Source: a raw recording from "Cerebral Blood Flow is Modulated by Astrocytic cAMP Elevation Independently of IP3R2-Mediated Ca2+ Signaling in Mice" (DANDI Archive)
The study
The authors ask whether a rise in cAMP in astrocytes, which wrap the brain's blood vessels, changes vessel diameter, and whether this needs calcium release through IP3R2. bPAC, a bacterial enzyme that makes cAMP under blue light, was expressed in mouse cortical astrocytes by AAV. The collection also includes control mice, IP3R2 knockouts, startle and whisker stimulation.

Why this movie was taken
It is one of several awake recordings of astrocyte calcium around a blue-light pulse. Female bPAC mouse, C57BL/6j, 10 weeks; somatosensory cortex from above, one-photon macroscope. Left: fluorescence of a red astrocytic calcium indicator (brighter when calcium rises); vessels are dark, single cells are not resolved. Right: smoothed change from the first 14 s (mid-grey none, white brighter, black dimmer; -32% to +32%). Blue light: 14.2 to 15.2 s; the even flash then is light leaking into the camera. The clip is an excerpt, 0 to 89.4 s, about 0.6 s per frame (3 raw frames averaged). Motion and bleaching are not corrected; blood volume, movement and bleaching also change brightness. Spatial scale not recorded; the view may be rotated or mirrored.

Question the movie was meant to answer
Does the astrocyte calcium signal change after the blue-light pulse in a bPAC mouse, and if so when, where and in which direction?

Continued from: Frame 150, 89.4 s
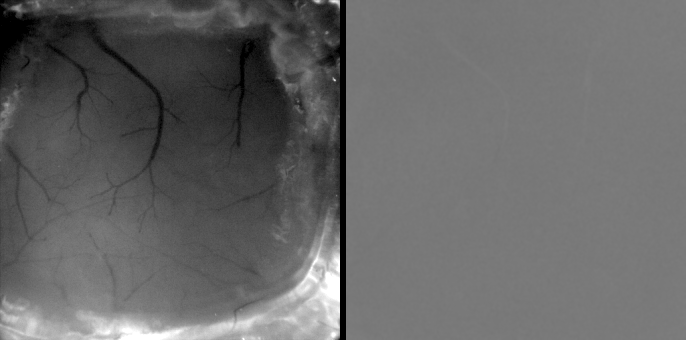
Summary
Astrocytes tile the cortex and contact its vessels; blue light lets bPAC make cAMP inside them, while the indicator reports their calcium. Until 13.8 s the network was quiet. Leaked light masked the start of the pulse, but by 15.0 s, with the leak allowed for, most of the window was already rising, strongest around the far branches of the large pial vessel. Calcium kept climbing after the light ended, peaked at 16.2 to 16.8 s, halved by about 20 s and fell everywhere together until about 23 s. A small residue was mostly gone by 43.8 s. This looks like a shared trigger releasing or admitting calcium, followed by removal, rather than a slow cell-to-cell wave. Weak cortex-wide brightenings at 26.4 and 34.2 s came without movement, while vessels brightened too, so a passing dip in blood content probably contributed. A further one near 65 s came with a small displacement of the brain, so arousal and movement may have contributed. Afterwards the signal drifted to 2 to 4% below baseline, margin included, to 89.4 s. Pial vessels showed no clear diameter change, only faint, reversible traces in the change map.

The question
Yes: the astrocyte calcium signal rose after the pulse, across nearly the whole window. It reached about 33% around the smaller branching vessels and about 15 to 17% near the short, straight vessel. The frames from 15.0 to 16.8 s show the rise, 18.0 to 22.2 s the fall, and 23.4 to 43.8 s the slow tail; no sustained drop below baseline confined to the cortex followed. Timing, place and direction are answered clearly, except for the exact onset, hidden by leak within the pulse. The cause is answered partly: a control mouse of the same study, given the same pulse, stayed at its pre-light level, although its indicator later reported a large spontaneous rise, while other recordings from bPAC mice rose as here. That favours cAMP over indicator photoactivation and, less strongly, over light-evoked startle, because it is one animal that had just come down from a spontaneous rise. IP3R2 is not tested.

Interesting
1. Astrocytes in different territories shared timing closely but differed in response size (16.2 s). This could reflect bPAC dose, light or local excitability. The difference is clear, its cause unknown. Mapping bPAC expression and stepping light power would test it.

2. The calcium rise ended within about seven seconds, although cAMP probably persisted; in neurons bPAC-made cAMP takes about 10 s to halve [PMC8522238]. Store release may inactivate, or calcium may follow the onset of cAMP or a brief arousal surge, which can raise astrocytic calcium without cAMP [PMC6981284]. The decay is clear, the mechanism a guess. Imaging a spectrally compatible cAMP sensor with calcium, giving paired pulses, and blocking noradrenaline receptors would help separate these.

3. The pial vessels stayed darker than masking predicts as calcium fell (20.4 to 23.4 s), and the large one often left bright traces late (55.2, 89.4 s), without sideways movement. This could be slightly more blood, then slightly less. Confidence is low, because outlines stayed unchanged, similar small fluctuations occurred before the light, and blue light alone can dilate surface arterioles [PMC5290324]. Two-photon diameter measurements, with pupil and movement tracking and bPAC-free controls, would test it.

